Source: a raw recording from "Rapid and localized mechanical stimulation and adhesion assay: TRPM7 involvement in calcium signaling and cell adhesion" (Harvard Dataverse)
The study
The authors vibrate a soft gel beside cultured human umbilical vein endothelial cells (HUVECs) with a glass probe and record intracellular calcium. One series varies the gel coating to alter adhesion; another compares TRPM7 siRNA with non-targeting siRNA.

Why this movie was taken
It is one of many single-field recordings made to compare conditions, not chosen for what it shows. This is the low-fibronectin condition: 20 kPa polyacrylamide, 5% of the normal fibronectin, no crosslinker, no siRNA, 37 C. Left: DIC. Right: same field, YPet/ECFP ratio of the Cameleon calcium sensor (higher = more calcium), log colour scale: blue 1.5 or less, cyan 2.0, green 2.7, yellow 3.7, red 5 or more. Brightness follows sensor fluorescence; colour in dim areas is unreliable. 40x widefield; pixel size not recorded (about 0.4 µm, inferred). 22 unevenly spaced frames: 0-50 s every 10 s, then 80, 110, 140, 170, 245, 251 s, 261-311 s every 10 s, then 341, 371, 401, 431 s. The stimulus falls in the gap between frames 10 and 11 (170-245 s): probe set about 6 µm from the cell edge, vibrated briefly (about 207 Hz), lifted. The vibration is not filmed and probe position is not logged. Fluorescence was smoothed and background-subtracted; no bleach or drift correction.

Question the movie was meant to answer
Does the calcium ratio differ before and after the stimulus on this coating and, if so, where and when?

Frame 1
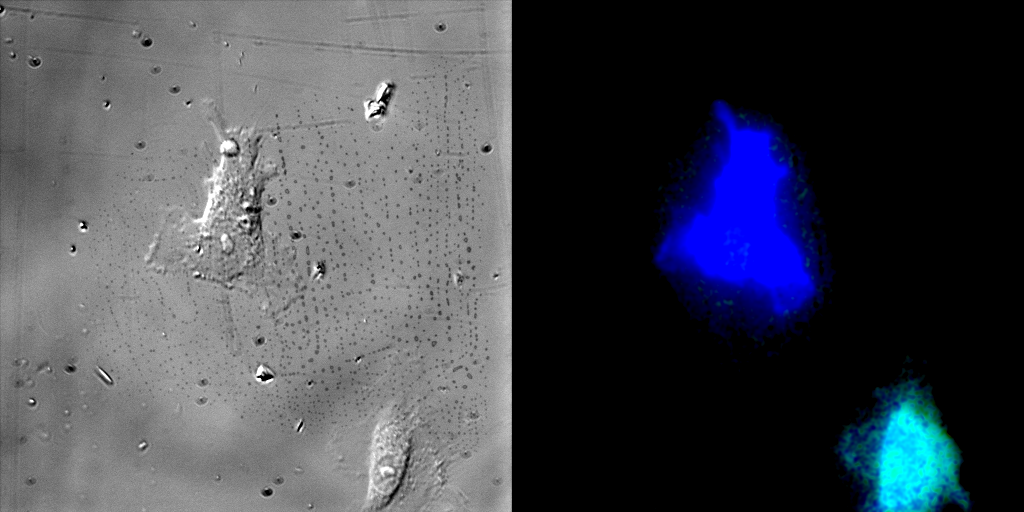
Two human endothelial cells sit on a soft gel carrying little fibronectin, so their integrins have few ligands through which to grip and feel the substrate. In resting endothelium, pumps in the plasma membrane and ER hold cytosolic calcium near 100 nM against steep gradients. Opening membrane channels, or IP3 receptors on the ER, lets calcium surge in. Calcium binding folds Cameleon, increasing energy transfer from ECFP to YPet and raising the ratio. The experiment will shake the gel beside a cell, asking whether force carried through sparse adhesions can still open this path, perhaps through stretch-sensitive channels such as TRPM7.

Before any stimulus, the upper cell appears quiet: its ratio lies at or below 1.5 nearly throughout, the scale's floor, so small differences there are hidden. It is attached and polarized, with a broad, thin lamella at one end and a narrow process, possibly a retracting tail, at the other. The neighbour, more compact and cut off by the field edge, reads about 2.0 across its thick body. That may be higher resting calcium, or a cell-to-cell difference in sensor or background; its patchy thin margin is too dim to trust. One frame cannot show whether either level is steady.

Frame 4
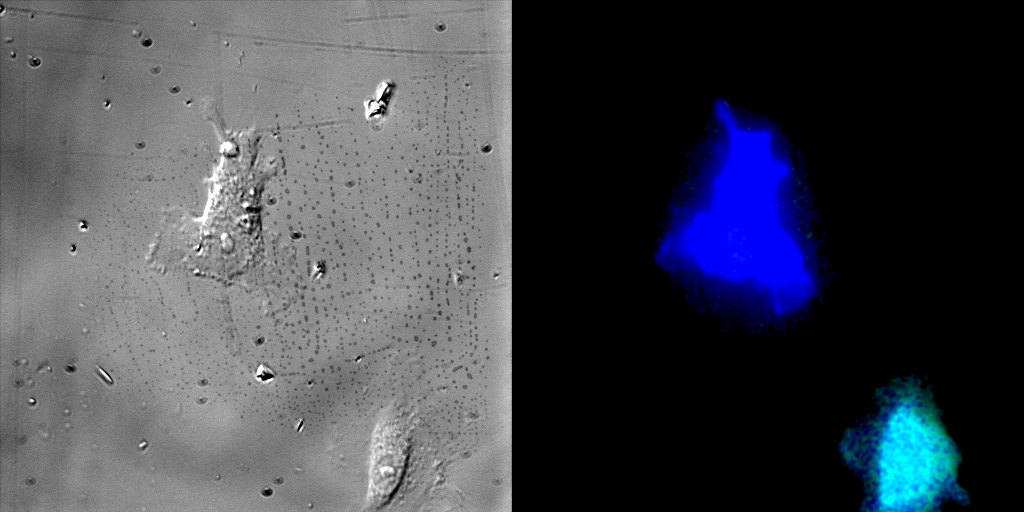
Both cells hold their calcium steady before the stimulus, with no spike or wave in these four frames. On the uneven recording schedule they span only about 30 s. The upper cell stays at the bottom of the ratio scale, as expected if leak into the cytosol is balanced by pumps in the plasma membrane and ER, though small fluctuations below 1.5 would not show.

The neighbour stays near 2.0, shifting only slightly and without a trend. That weakens the idea that the first frame caught it at the peak or in the fast decay of a transient, but a slow elevation or a sensor or background offset remains possible. Its dim margin still flickers too much to read.

The upper cell is not mechanically still, however. The beaded front of its lamella draws back by about 1 µm, while the narrow process and the neighbour's outline hardly change. Actomyosin pulling on a sparsely anchored edge probably drives this slow retraction. The reference before the stimulus is therefore quiet in calcium, but it already includes a margin that is being withdrawn.

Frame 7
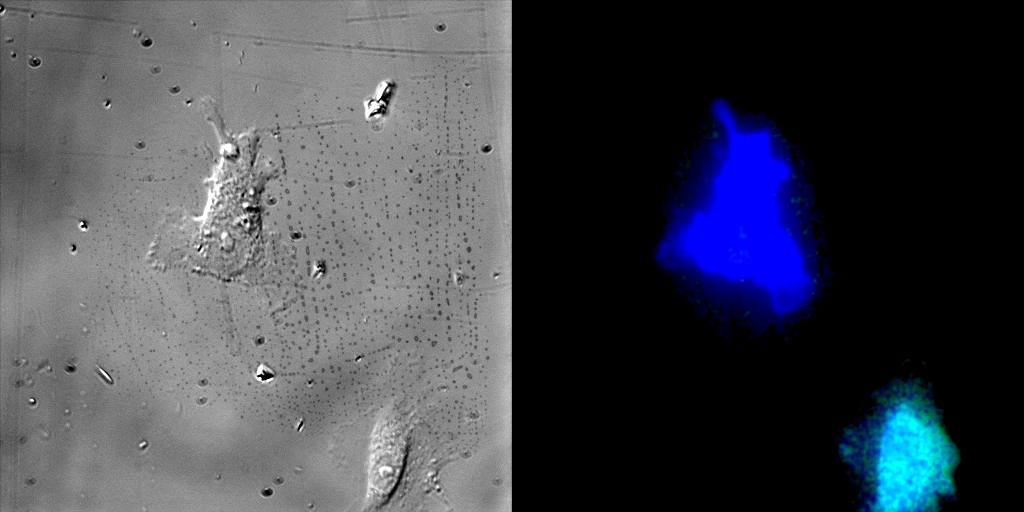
Calcium handling stays at its resting balance, with no spike or wave in either cell. By the recording schedule these frames run from about 30 to 80 s, still before the stimulus. The upper cell remains at or below 1.5; its faint specks flicker individually but keep clustering near the nucleus, where the ratio may sit just above the floor. The neighbour's thick body holds near 2.0, so its higher ratio is sustained for over a minute. That argues further against a brief transient, but cannot separate raised resting calcium from a sensor or background offset. A brief spike could also have escaped the 30 s gap before the last frame.

The neighbour starts to withdraw a small process on its outer side: by 80 s only a stub remains in the sensor signal, and round beads of material gather at its base along thin strands. Loss of a few adhesions and actomyosin pulling could do this, with no matching calcium change in the body. The upper cell shortens too. Its lamella front retracts by roughly another 1 to 1.5 µm, and the round body at the base of its narrow process begins to shift toward the nucleus. Both cells are therefore retracting parts of their margins before any vibration.

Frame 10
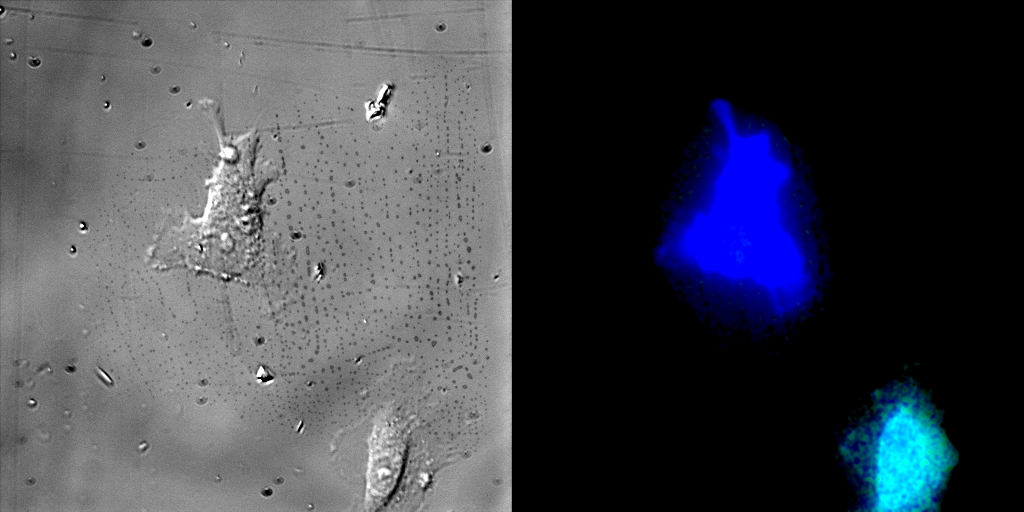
The neighbour completes the withdrawal of its outer process while calcium in both cells stays at its pre-stimulus level. By the recording schedule these frames run from about 80 to 170 s, so this is the last view before the gel is vibrated. The process is gone by 110 s, and the beads at its base gather into a granular cluster that is compact by 140 s and then stays put. Thin strands still tether the cell edge farther along, leaving a concave margin. The withdrawn membrane and cytoplasm probably folded up as the adhesions at the tip let go and actomyosin pulled, although the cluster's content cannot be seen.

The upper cell stays at or below 1.5 and the neighbour's body near 2.0, with no spike or wave in the sampled frames, though 30 s spacing could miss a short one. The neighbour's level has now lasted nearly three minutes, which fits a steady set point or an offset rather than a decaying transient.

The upper cell's beaded front becomes more sharply ridged but retracts by less than 1 µm, slower than before. At its other end the margin between the narrow process and the next anchored point tightens into a straight, then slightly concave edge. The neighbour's thin margin gains a clearer arc. These changes suggest ruffling and tension in the actin network without a calcium change.

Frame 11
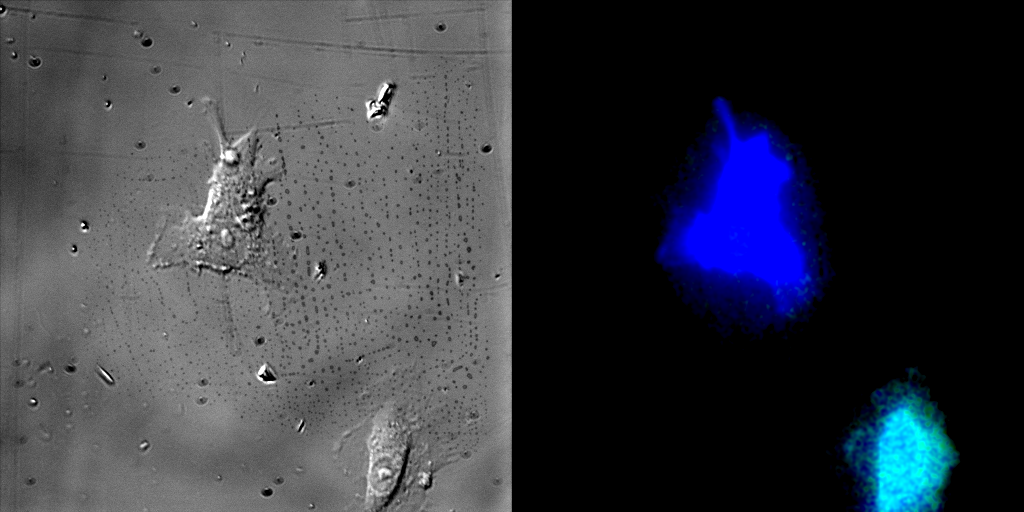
The gel has now been vibrated, since this is the first frame after the stimulus gap (about 245 s on the recording schedule), yet neither cell shows a body-wide calcium surge. The upper cell's body stays at or below 1.5 and the neighbour's at about 1.94, as before. Little calcium may have entered or been released, perhaps because sparse adhesions passed on too little force; in the upper cell a rise could also hide below the scale's floor.

One local difference is new: patches of higher ratio, up to about 1.7, appear at the corner of the upper cell's lamella that faces the neighbour. Sensor signal there is about a tenth weaker, but equally dim parts of the same cell, and this corner before the stimulus, show far fewer patches, so dimness alone does not explain them. A small, confined calcium entry is plausible. In earlier work with this kind of stimulus on full fibronectin, a fifth of HUVECs responded only near the probe [PMC3203865]; here the probe's position is not logged, and a movement artefact remains possible.

The same corner has lost the sharp outer edge it had at 170 s, and the lamella's front has drawn back by about 2 to 3 µm. That is faster than in the previous 90 s but similar to the first 80 s, so retraction had begun before the vibration and need not have been caused by it. The tip of the narrow process is also thinner.

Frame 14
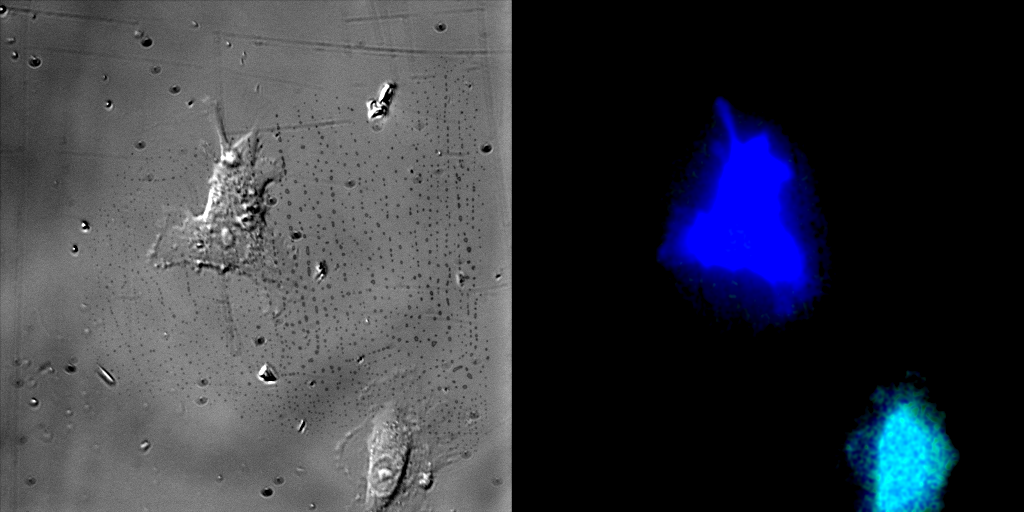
The upper cell clears its small lamella signal while the rest of its body stays at or below 1.5 and the neighbour's near 1.9 over about 245 to 271 s on the recording schedule. No delayed wave follows the vibration, so spreading release from the ER is not seen.

The higher-ratio patches at the corner facing the neighbour fall to less than half within about 6 s and are nearly gone by about 261 s. Pumps and exchangers removing a small, local calcium entry would produce such a decline. Cameleon signal in the corner does not recover as the patches fade; it keeps falling. A noisier ratio in a dimmer region should have given more patches, not fewer, which favours a brief local calcium rise. It remains modest, from one corner of one cell, and passing movement of the lamella after the probe was lifted could still contribute.

Both cells stay attached, but the upper cell's lamella goes on withdrawing: its front moves back by about another 1 µm and its corner thins. Retraction therefore outlasts the calcium candidate, as expected if contraction and adhesion loss that were already under way drive it.

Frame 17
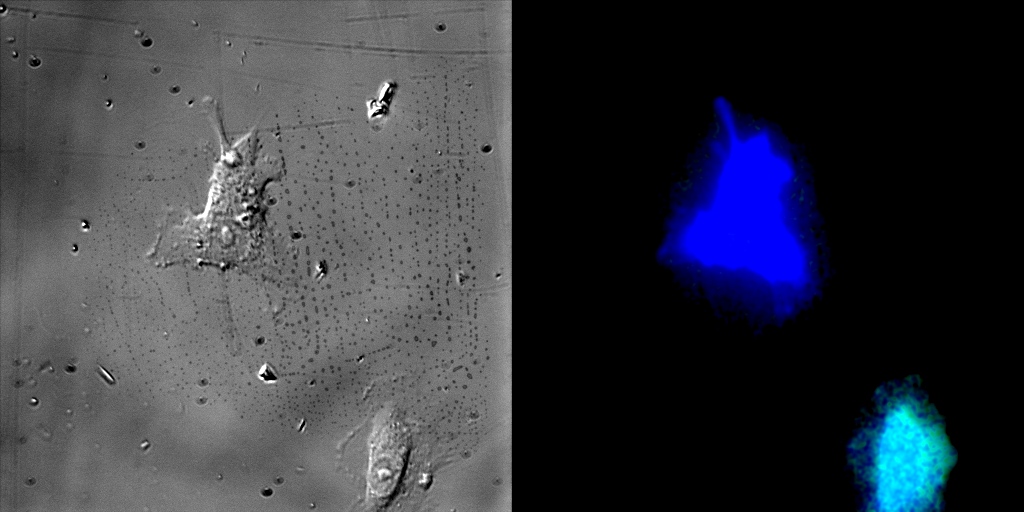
Calcium in the upper cell stays at or below 1.5 from about 271 to 301 s on the recording schedule, so no delayed wave appears within a minute of the first post-stimulus frame. Only flickering specks remain in dim margins. The earlier disturbance at the lamella corner therefore did not spread to the cell body or recur.

The neighbour's core holds near 1.9. Its outer flank, away from the upper cell, swings from about 1.9 to just over 2.0 in the last two frames, but it reached nearly the same values several times before the stimulus. This is resting scatter in thin cytoplasm more than a calcium rise, and it need not involve the vibration.

Both cells remain attached. The upper cell keeps pulling in its lamella: the front retracts by about another 1 µm, mostly by 291 s, and the sensor signal in the corner facing the neighbour goes on falling as that corner thins. The narrow process stays as thin as it was at 245 s, so its narrowing has lasted, while its tip still holds the same place on the gel. A margin that shortens between points that hold fits continued tension on a few adhesions, without calcium rising in the body.

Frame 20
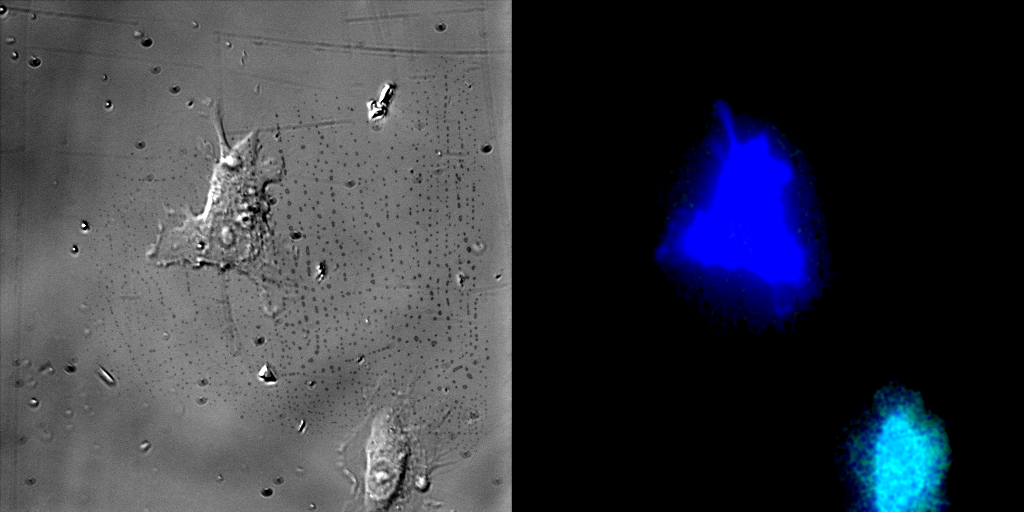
Calcium in both cells stays at its earlier level from about 301 to 371 s on the recording schedule, two minutes after the first post-stimulus frame. The upper cell's body remains at or below 1.5, with only the familiar faint specks near its nucleus, so no late release from the ER is seen, though a short spike could fall in the 30 s gaps. The neighbour's outer flank wavers between about 1.9 and 2.0 and does not spread inward, as resting scatter would.

The neighbour is remodelling its margins. By about 341 s a new curved ridge stands on its thin margin beside the nucleus, on the side toward the upper cell, and it has changed shape by 371 s. This looks like a ruffle, where actin lifts or folds a loosely anchored lamella. On its outer flank the thin edge draws in and sensor signal there falls by about a third, so the cell is withdrawing on one side while its other margin stays active. Debris on the gel keeps nearly the same sharpness, so a focus change is too small to create these structures.

The upper cell's lamella front has stopped retracting, and the tip of its narrow process dims a little more while staying in place.

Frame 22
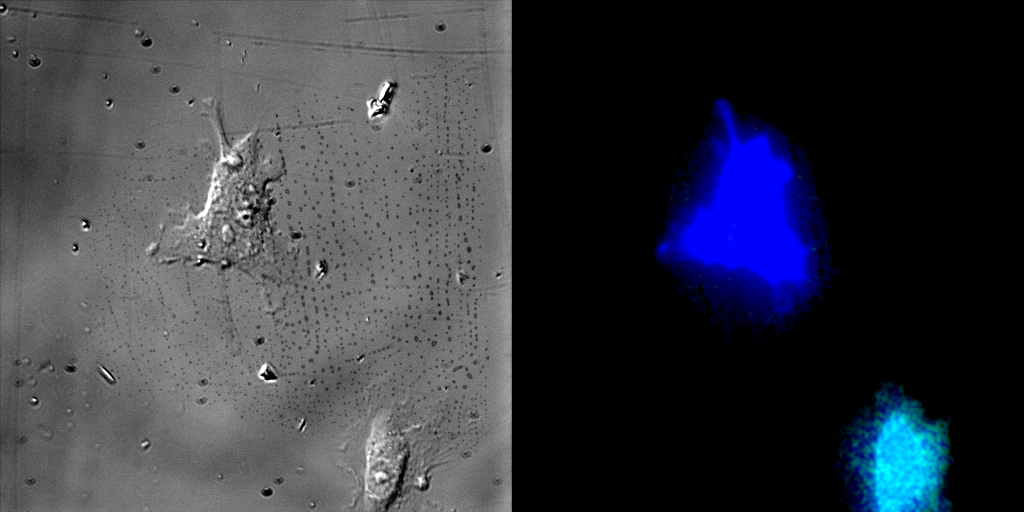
Both cells end the recording without a calcium surge: about 186 s after the first post-stimulus frame on the recording schedule, the upper cell's body remains at or below 1.5. The neighbour's body dips to about 1.85 at about 401 s and recovers to 1.9 by 431 s. The faint specks across the upper cell disappear and partly return in step. Two separate cells shifting together suggests a small change in background more than calcium extrusion.

The neighbour goes on reshaping its margins while its calcium stays flat. The ruffle beside its nucleus shifts and breaks up, and part of its outer flank draws in to a concave notch, with a thin, straight ridge becoming clearer along the withdrawn edge. Membrane and actin bunching as a weakly held edge pulls back would look like this. The upper cell stays attached and its lamella front hardly moves, so its earlier retraction has ended.

On this sparse fibronectin, then, no sustained or late body-wide response appears. Weak force transfer through few adhesions could explain that, but this recording cannot test it. In the upper cell a rise below the scale's floor remains possible, and in both a very brief one during the unfilmed gap.

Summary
Resting endothelial cells balance calcium leak against pumps in the plasma membrane and ER. Force carried through adhesions could open channels and upset that balance, raising the Cameleon ratio. Times here follow the recording schedule.

From 0 to 170 s, before the stimulus, the upper cell's body stayed at or below 1.5 and the neighbour's near 1.95. Both were unchanged at 245 s, the first frame after vibration. Higher-ratio patches then appeared at the upper cell's lamella corner facing the neighbour and had nearly gone by 261 s. No wave followed to 431 s, and the neighbour ended slightly lower, at about 1.9.

Both cells withdrew parts of their margins while calcium in their bodies stayed flat. The upper cell's lamella front drew back by about 4 to 8 µm (at the inferred scale), starting before the stimulus, continuing across the gap and stopping near 300 s. Its opposite end became concave between anchored points, and the round body at the base of its narrow process and a marker in the nucleus came about 8 µm closer together. The neighbour withdrew an outer process between about 50 and 110 s, and later ruffled one margin while pulling in its outer flank.

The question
The movie answers partly. Body-wide ratio does not differ visibly before and after the stimulus: the last frame before it (170 s) and the first after it (245 s) match in both cells, and no sustained or delayed rise appears through 431 s. In the neighbour the change is under 1%, well inside the 10% band that earlier work with this method called non-responsive [PMC3203865]. The upper cell's body cannot be classed, because it sits at the 1.5 floor.

The only candidate response is the upper cell's lamella corner at 245 to 261 s. At equal sensor brightness it holds several times more raised patches than the same corner just before the stimulus or the rest of the cell, and these fade while the corner goes on dimming, so weak signal alone does not explain them. A confined calcium entry near the probe is plausible, but the rise is small and the probe's position is unknown. The neighbour's flank values near 291 to 301 s lie almost within its scatter before the stimulus.

A rise confined to the 75 s gap is possible but less likely: five stimulated cells in other recordings of this dataset, three on low and two on full fibronectin, were all still raised when imaging resumed and for at least about 15 s after. Because some low-fibronectin cells did respond, this one field cannot show that low fibronectin is the reason for the silence here.

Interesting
1. The upper cell's margins pull inward into concave arcs between points that hold, including the tip of its narrow process. Actomyosin tension on a few surviving adhesions could do this without a calcium surge. I am confident of the shape change and that it began before the stimulus, but less of the cause; the front's speed across the gap resembles that of the first 80 s, so a link to vibration is not shown. Unstimulated controls, blebbistatin and paxillin imaging would test it.

2. The neighbour's outer process is a stub at 80 s and gone by 110 s, and its beads of material gather into a compact cluster by 140 s that remains to the end. This may be membrane and cytoplasm folding up after local detachment. Confidence is high for the loss and low for the cluster's identity; a membrane dye with faster DIC would help.

3. The two cells keep different ratios throughout, perhaps reflecting different resting calcium. Confidence is low, because background or sensor differences could do the same, and the faint specks near the upper cell's nucleus also fade over time, hinting at drift. Calibrating each cell with ionomycin and EGTA would decide.

